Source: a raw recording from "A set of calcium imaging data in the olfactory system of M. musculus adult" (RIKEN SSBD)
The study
In vivo two-photon GCaMP imaging of the adult mouse olfactory system (sensory neuron cell bodies, their axon terminals in glomeruli, and mitral/tufted cells), comparing activity during nasal airflow and during odors at several dilutions.

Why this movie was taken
It is one trial of a concentration series that also has blank, amyl acetate and stronger ethyl hexanoate trials. A living, tracheotomized mouse expresses GCaMP3 (brighter when calcium rises) in mitral/tufted cells; the imaged parts are inferred to be dendrites in glomeruli. Odor: ethyl hexanoate 1:900 (inferred from the file label). Artificial sniffing, one cycle per 0.6 s (inferred). Stimulus times are not recorded; onset near 55 s is inferred from sampled trials of the series, and the end is unknown. Both panels show the same 501 x 24 µm strip, 0.66 µm per pixel. Top: fluorescence, lightly smoothed. Bottom: dF/F against the 48-53 s mean, 4 µm blur; black no change, red +30%, yellow +80%, white +150% or more, blue -25%, cyan -50%. 198 frames, 0.111 s apart, each the mean of 3 scans, cover 48.0-69.8 s of a 73 s recording. Detector offset not subtracted; no motion or bleaching correction.

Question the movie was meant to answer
Does mitral/tufted calcium change during this odor trial and, if so, where along the strip, when and in which direction?

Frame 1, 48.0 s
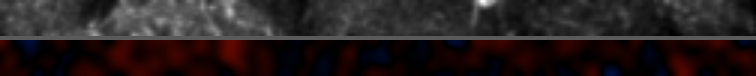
The strip crosses the input layer of the olfactory bulb, where mitral and tufted cells spread their apical dendrites into glomeruli. In each glomerulus, axons of sensory neurons sharing one odorant receptor release glutamate onto these dendrites, while periglomerular and short-axon cells restrain both the axon terminals and the dendrites. Excitation lets calcium in through NMDA receptors and voltage-gated channels, including during spikes that travel back into the tuft, and GCaMP3 brightens. Suppression can dim it only where ongoing activity holds calcium above its floor. Because the trachea is bypassed, artificial sniffs set nasal airflow, which can itself drive some sensory neurons; the trial asks what dilute ethyl hexanoate adds.

About seven seconds before the inferred onset, the dendrites appear to be at rest with modest ongoing activity. Fine, mottled neuropil, brightest in one broad patch bounded by darker gaps, probably marks glomerular tufts and the spaces between them; a very bright spot with a thin process may be a tufted cell body or thick dendrite. Calcium signal sits slightly above the reference in parts of the bright patch, with weak scattered dips elsewhere. Airflow-driven or spontaneous activity could explain this, but so could noise, slight movement or early bleaching, and one frame cannot separate them.

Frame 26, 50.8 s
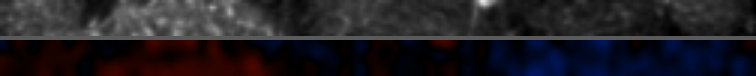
The tufts are already active before the inferred odor onset, filling and emptying with calcium once per artificial sniff. In the bright patch the signal peaks about 9-11% above reference at 48.4, 49.1, 49.7 and 50.2 s, sinks 9-13% below it in between, and is climbing again now. The dendrites on the near side of the dark gap swing almost in step, at about two thirds the size. Near the strip's far end another patch also cycles, but about 0.2 s later, a third of a sniff, so it is often high while the bright patch is low.

A rhythm this regular, with the fine dendrites staying in place and a separate phase at the far end, argues against noise, bleaching or focus movement. Airflow-driven sensory input reaching each glomerulus at its own point in the sniff is the simplest explanation, with coupled dendrites inside one glomerulus filling together. Odor effects must exceed these swings.

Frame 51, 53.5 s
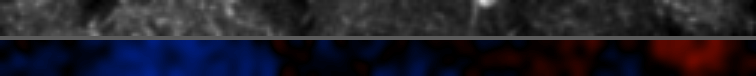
The tufts keep cycling once per sniff with no sustained change in the bright patch, still before the inferred odor onset. Its calcium signal peaks at 50.9, 51.5, 52.1, 52.6 and 53.3 s, at about 9-14% above reference, and dips about 10% below in between; it is in a trough now. Each cycle takes 0.6 s, matching the inferred sniff, so airflow-driven sensory input remains the likely pacemaker.

The tufts beyond the bright cell body or dendrite add something slower: from 51.4 s their whole sniff cycle shifts upward, from a few percent below reference to roughly 5% above, with peaks near 10%, and it settles only now. The far-end patch also peaks higher, near 9-12%, at 52.9 and 53.5 s. Such local drifts, without odor, probably reflect spontaneous or modulatory changes in excitability, and show how large a slow change can be without a stimulus. The far-end patch still peaks about a third of a sniff after the bright patch.

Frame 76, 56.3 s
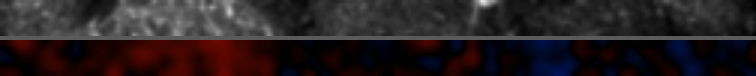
The tufts keep their modest sniff rhythm through the inferred odor onset, and no odor response stands out yet. In the bright patch calcium peaks at 53.9, 54.4, 55.1, 55.6 and again now at 56.3 s, each about 8-11% above reference, with dips of 10-13% between them; neither changes at 55 s. The middle patches dip by only a few percent in the same troughs. The far-end patch peaks at 10-11% at 54.1 and 54.6 s, then at 4-6%, still about a third of a sniff after the bright patch.

The dendrites on the near side of the bright patch's dark gap largely swing with it. They may belong to one glomerulus beneath a vessel, or to two with similar sniff phases. In the stronger ethyl hexanoate trials of this series, clear responses begin near 55.1 s, so by now odor here is either too dilute for these glomeruli or has not yet arrived.

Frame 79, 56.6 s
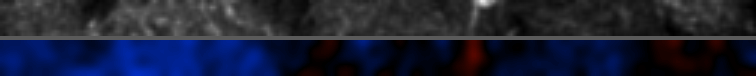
The tufts of the bright patch empty of calcium within a third of a second, the falling half of one 0.6 s sniff. Their signal goes from about 8% above reference at 56.3 s to near reference by 56.4 s, about 8% below at 56.5 s and 13% below at 56.6 s, dimming while the fine dendritic texture stays in place. This nearly steady fall is expected if excitation pauses and calcium is pumped out, with GCaMP3's own decay limiting the rate. Active inhibition is not required, because the reference averages over peaks and troughs.

The far-end tufts instead rise at 56.4 s, stay up at 56.5 s and fade by 56.6 s. They therefore peak just after the bright patch here, as in earlier cycles, which supports different sniff phases and argues against whole-field movement. The middle patches dip only weakly, and nothing yet separates an odor effect from the airflow rhythm.

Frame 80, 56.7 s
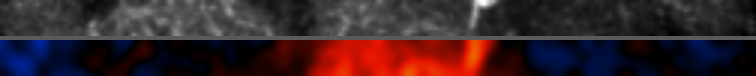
The tufts between the bright patch and the bright cell body or dendrite suddenly fill with calcium, giving the first convincing candidate for an odor response. Within one 0.11 s frame their signal goes from near reference to about 27% above it, more than twice any earlier swing. The rise spans about 120 µm, large for one glomerulus (median effective diameter about 78 µm in adult mice [PMC12686850]) but possible. Fine dendrites brighten in place, so movement is an unlikely cause. The thin process at the bright cell body rises with them, to about 37%.

Such a synchronous onset probably reflects a volley from sensory axons sharing one receptor, amplified by dendritic coupling and back-propagating spikes. The bright patch returns to reference on its usual upstroke, but the dendrites across the dark gap, which normally refill with it, stay about 8% low.

The onset is 1.6 s later than in the stronger trials of this series yet as steep, so odor probably arrived late rather than building up slowly.

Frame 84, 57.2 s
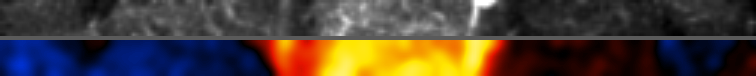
The responding tufts keep filling with calcium for about 0.3 s, reaching roughly 85% above reference by 57.1 s and doubling at the best spots, then ease to about 75% by 57.2 s. This far exceeds the earlier airflow swings and supports an odor response. The decelerating rise fits a burst of sensory input with GCaMP3 lagging behind; the slow fading suggests excitation continues or clears slowly.

A thin process in the gap beside the bright patch began to rise with them at 56.7 s but climbs more slowly and is still gaining at 57.2 s, near 45%. It may be a dendrite of a responding cell; weaker rise around it could be out-of-focus light. The process at the bright cell body exceeds 90%.

The dendrites across the dark gap miss their sniff peak: at 56.9-57.0 s they stay 6-8% below reference while the bright patch reaches about 7% above, close to its usual peak. They therefore look like a separate glomerulus, losing airflow drive as the responders fire. Lateral inhibition or direct odor suppression of its sensory neurons could explain this.

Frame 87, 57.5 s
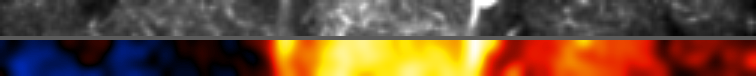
A second group of tufts, beyond the bright cell body or dendrite, now joins the response, about 0.7 s after the first. The first odor sniff leaves its calcium signal only about 5% up; then it jumps to 24% above reference at 57.4 s and about 39% by 57.5 s, more at one spot. Dendrites across this patch brighten on their own schedule, so light spreading from the first responders is unlikely. The same lag of 0.6-0.7 s appears in the stronger ethyl hexanoate trials, so a receptor threshold that takes longer to reach in weaker odor does not explain it. The one-sniff lag suggests this glomerulus fires only when a second sniff adds to the first.

The first responders gain again, to about 95% at 57.4 s, one sniff after their onset, which strengthens the odor reading. The bright process averages nearly 120%, locally close to 145%.

The bright patch now shows a weaker peak, about 3% above reference instead of 8-14%, and the dendrites across the dark gap stay 5-12% low without one. Both fit reduced drive or inhibition. The far-end tufts reach 14%, their largest rise so far, though barely beyond their airflow peaks.

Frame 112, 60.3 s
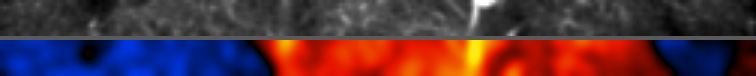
The responding tufts refill on every sniff for over three seconds, so the odor drives sustained excitation, but the two groups adapt differently. The first responders' peaks sink steadily, from about 95% above reference at 57.4 s to 80% at 58.1 s, 60% at 59.3 s and about 50% by 59.8-60.0 s, with troughs some 20 points lower; the present 34% is such a trough. Sensory receptor adaptation, transmitter depletion or presynaptic inhibition by periglomerular cells could reduce the drive. The second group's peaks instead hold or grow slightly, from 39% to 47%.

The bright patch keeps its rhythm at a lowered level, peaking about 5-7% below reference and dipping 15-19% below. The dendrites across the dark gap sit 10-16% low and lose most of their rhythm. In the blank trial neither region falls at this time, which favors an odor effect. Lateral inhibition is possible, but elsewhere suppressed mitral/tufted calcium nearly always came with less glutamate input [PMC8059884], so weaker sensory drive is as likely. The far-end tufts' peaks shrink toward reference.

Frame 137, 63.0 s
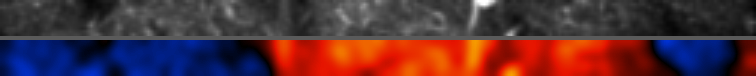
The responding tufts are still refilled by each sniff more than six seconds after the response began, but the second group is starting to lose its drive. The first responders' peaks ease from about 45% above reference at 60.5 s to 36% at 61.7-62.3 s and reach 41% at 62.9 s, with troughs near 20%. The second group peaks at 41-50% on every sniff through 62.4 s, so it really does not adapt, yet its next peak at 62.9 s reaches only 26%. The process at the bright cell body declines from peaks of about 77% to 54%, consistent with slow adaptation in that cell.

The bright patch swings between about 5% and 19% below reference, so airflow input persists around a lowered level; because its peaks creep upward, gradual dimming is unlikely. The dendrites across the dark gap stay 10-17% low with little rhythm. The far-end tufts return to reference at each peak until 62.3 s, then sink to about 10% below as the second group weakens, as if odor had been supporting them slightly.

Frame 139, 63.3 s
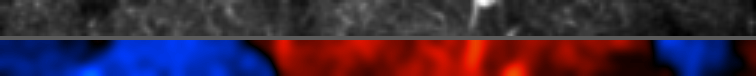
The responding tufts lose about half their calcium signal within 0.2 s as sensory input pauses and calcium is cleared. The first responders drop from about 38% above reference to 19%, no lower than their trough at 62.6 s, one sniff earlier, so for them this could still be an ordinary sniff trough. The second group drops from 26% to about 12%, below all its sniff troughs since it joined, and follows an already weak peak; odor drive to it is therefore probably waning. The process at the bright cell body keeps a higher level, near 33%.

The bright patch falls in step, from about 10% to 19% below reference, no deeper than earlier troughs, so its own airflow rhythm explains this without extra inhibition. The dendrites across the dark gap instead turn upward by 63.3 s, and the far-end tufts change by only a few percent, which argues against a focus shift. That divergence again favors two glomeruli rather than one beneath a vessel.

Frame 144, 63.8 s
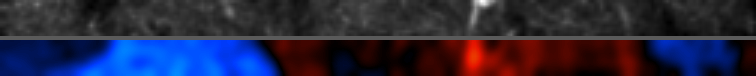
The responding tufts lose the sniff-by-sniff refilling that sustained their plateau, so odor drive is probably ending. The first responders sink from 19% above reference to about 3%, with no peak near 63.6 s when one was due. The second group shows only a faint one, about 14%, before reaching 8%. The process at the bright cell body holds near 35%, then eases to about 30%.

Airflow has not stopped, because the dendrites across the dark gap suddenly regain their sniff peak, rising to about 3% above reference at 63.4-63.5 s and falling to 9% below by 63.8 s. They are released as the responders fade, as expected if odor itself or the responders had been holding them down. The bright patch does the opposite: its upstroke fails and it sinks to about 29% below reference, its lowest yet. The 1:300 trial has a similar trough after odor, although there the patch had just been mildly raised, so this looks like a genuine off-response rather than dimming. Slow inhibition or a drop in sensory input could cause it; simple, immediate lateral inhibition by the responders would not.

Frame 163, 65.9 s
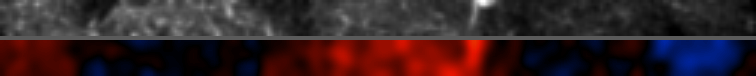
The bright patch's tufts recover sniff by sniff as the odor response fades, while airflow keeps pulsing their input. After a second trough of about 29% below reference at 64.4 s, their peaks climb from 20% below at 64.1 s to 15% at 64.7 s, 7% at 65.3 s and reference at 65.9 s, with each trough shallower too. This argues against bleaching or gradual dimming. Slow inhibition wearing off fits, as does recovery of sensory input.

The dendrites across the dark gap overshoot, peaking 10-18% above reference at 64.2, 64.7, 65.3 and 65.8 s, more than before odor, which suggests rebound after their suppression.

The second responders decline to about reference by 65.6 s. The first responders stay near it with faint pulses of up to 7%, then reach about 17% at 65.9 s, so their sniff refilling is returning. Residual odor falling into the range that drives them, or airflow input rebounding after adaptation or inhibition, could explain this. The far-end tufts stay about 10-13% low with little rhythm, so recovery is not uniform.

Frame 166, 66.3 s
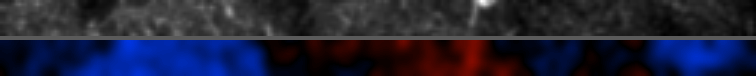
The tufts empty together after the 65.9 s pulse, as expected when sensory input pauses between sniffs and calcium is cleared. The bright patch and the dendrites across the dark gap fall first: by 66.0 s the patch is already about 8% below reference, and by 66.3 s about 15%, while the dendrites across the gap go from about 9% above to 5% below. The first responders hold near 16% until 66.0 s, then drop to about 4%, and the process at the bright cell body falls from about 24% to 13%. This slight lag fits a later sniff phase or slower clearance from a higher level.

The responders' pulse was therefore brief, not a renewed plateau. The far-end tufts stay about 12% low throughout, arguing against a focus shift. The bright patch's trough is much shallower than the 29% of 63.8 and 64.4 s, and shallower than the 21% of one sniff earlier, so its release from suppression is continuing even though this sniff has ended.

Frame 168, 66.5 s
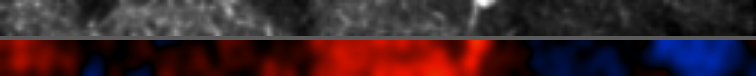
The tufts refill on the next sniff: calcium signal rises across the bright patch, the dendrites over the dark gap and the first responders, about 0.6 s after the 65.9 s peak. The bright patch moves first, from about 15% below reference to near it by 66.4 s and 4% above by 66.5 s. The dendrites across the gap go from about 5% below to 12% above. The first responders take their larger step a frame later, reaching about 23%, with the process at the bright cell body near 26%. Because their rise lags as well as their fall, a later sniff phase now looks likelier than slow clearance alone.

The responders' pulse thus repeats, at a size their pre-odor airflow swings of up to about 5% did not approach, which favors residual odor or rebound excitability. The second responders stay slightly below reference. The bright patch's peak is about half its former 10%, so its recovery is well advanced but not complete. The far-end tufts stay about 13% low, arguing against a focus shift.

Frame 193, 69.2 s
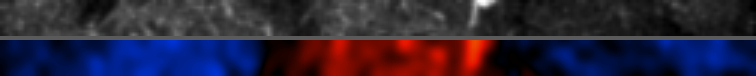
The first responders' sniff pulses are growing instead of fading. Their calcium peaks rise from about 27% above reference at 66.6 s to 29% at 67.8 s, 34% at 68.4 s and 37% at 69.0 s, and the troughs rise too, from 9% at 66.9 s to about 16% now. The process at the bright cell body peaks near 49% at 68.4 s, its highest for several seconds. Simple washout of odor would give shrinking pulses, so recovery from adaptation or rebound after inhibition is likelier, although residual odor could still be driving increasingly responsive sensory neurons. Similar pulses emerge late in the stronger ethyl hexanoate and the amyl acetate trials but not in the blank, so they are an after-effect of odor.

The bright patch swings from about 11-15% below reference to 5-7% above on each sniff, almost its full pre-odor range around a level only a few percent lower. Airflow input to it has therefore largely recovered. The second responders stay about 4% low and the far-end tufts about 10% low, so the network has not fully returned to its pre-odor state.

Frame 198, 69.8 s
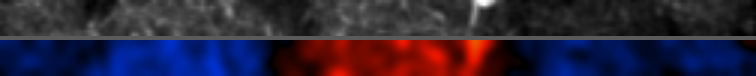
The tufts complete one full sniff cycle, filling and emptying with calcium and returning almost exactly to where they began in about 0.6 s. The bright patch rises from about 14% below reference to 5% above it at 69.5 s, then sinks back to about 14% below. The first responders climb from about 16% to 32% at 69.6 s and fall back to 18%, with the process at the bright cell body peaking near 41%. Their peak again trails by about a frame, supporting a later sniff phase.

This pulse is slightly smaller than the 37% of 69.0 s, so the responders' growth may be levelling off at strong, sniff-locked pulses; one cycle cannot settle that. Rebound or lingering odor could sustain them. The second responders and far-end tufts stay below reference with little rhythm, perhaps from inhibition or reduced input.

Overall, the trial probably shows odor excitation in two neighbouring patches from 56.7 s and 57.4 s, with suppression alongside. It ends before the network fully regains its pre-odor state.

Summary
Mitral and tufted cells receive sensory axon input on dendritic tufts within glomeruli, while local interneurons restrain axons and dendrites. Calcium entry during excitation brightens GCaMP3. From 48.0 to 56.6 s the tufts cycled once per 0.6 s sniff, by about 10% either side of reference in the bright patch and less elsewhere, each patch at its own phase. Airflow probably drives this, since the same rhythm runs through the blank trial.

At 56.7 s the tufts between the bright patch and the bright cell body or dendrite filled abruptly, reaching about 95% by 57.4 s. A second group, beyond that cell body, followed at 57.4 s, at 40-50%. Both refilled with each sniff for over five seconds; the first group adapted, the second did not. The second began to fail at 62.9 s and the first after 63.0 s. Meanwhile the bright patch was lowered from about 58 s, and the dendrites across its dark gap lost most of their rhythm from 56.7 s. As the responses ended, those dendrites rebounded above reference while the bright patch sank to about 29% below it at 63.8-64.4 s, then recovered almost its full swing. From 65.9 s the first responders pulsed again, growing to 37%.

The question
Yes, very probably. Calcium rises in two neighbouring patches in the middle of the strip, from 56.7 and 57.4 s (compare 56.6 with 60.3 s). It falls in the bright patch and in the dendrites across its dark gap until about 63 s, deepest in the bright patch just after. In the blank trial the two responding patches show no such rise, staying within about 9% of reference, and the suppressed regions do not fall while stimulation is expected, so these changes follow odor. The far-end tufts are less secure: they drop about 10-13% from 62.6 s, but a similar drop occurs at about 55-61 s in the blank. Responses start near 55.1 s in stronger trials and also end later here, so odor delivery was probably late. There is one trial per condition, the blank strip is slightly displaced, stimulus times are inferred, and the uncorrected detector offset makes amplitudes, probably underestimated, unreliable for comparing patches.

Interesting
1. Two regions are suppressed while their neighbours are excited, yet at the end one rebounds and the other, the bright patch, sinks further. A similar trough follows the 1:300 trial, where the patch had been mildly raised. Slow lateral inhibition is possible, but elsewhere suppressed mitral/tufted calcium nearly always came with less glutamate input [PMC8059884]. Confidence: high for suppression, low for its cause. Test: image axon terminals or glutamate alongside the tufts, and block GABA receptors or silence short-axon cells.

2. The second group starts about 0.7 s later, roughly one sniff, and the lag is the same at 1:300 and 1:100. That argues against weaker receptors waiting for odor to build up, and suggests it needs a second sniff. Confidence: high for the delay, low for the cause. Test: change the sniff interval; the delay should follow it.

3. After the decline, the first responders pulse several times more strongly than before odor, roughly a frame behind the bright patch. This recurs after stronger odors and amyl acetate, not in the blank. Recovery from adaptation, rebound, or lingering weak odor are possible. Confidence: high for the pulses, low for their cause. Test: measure odor clearance, pause airflow after odor, and record for longer.

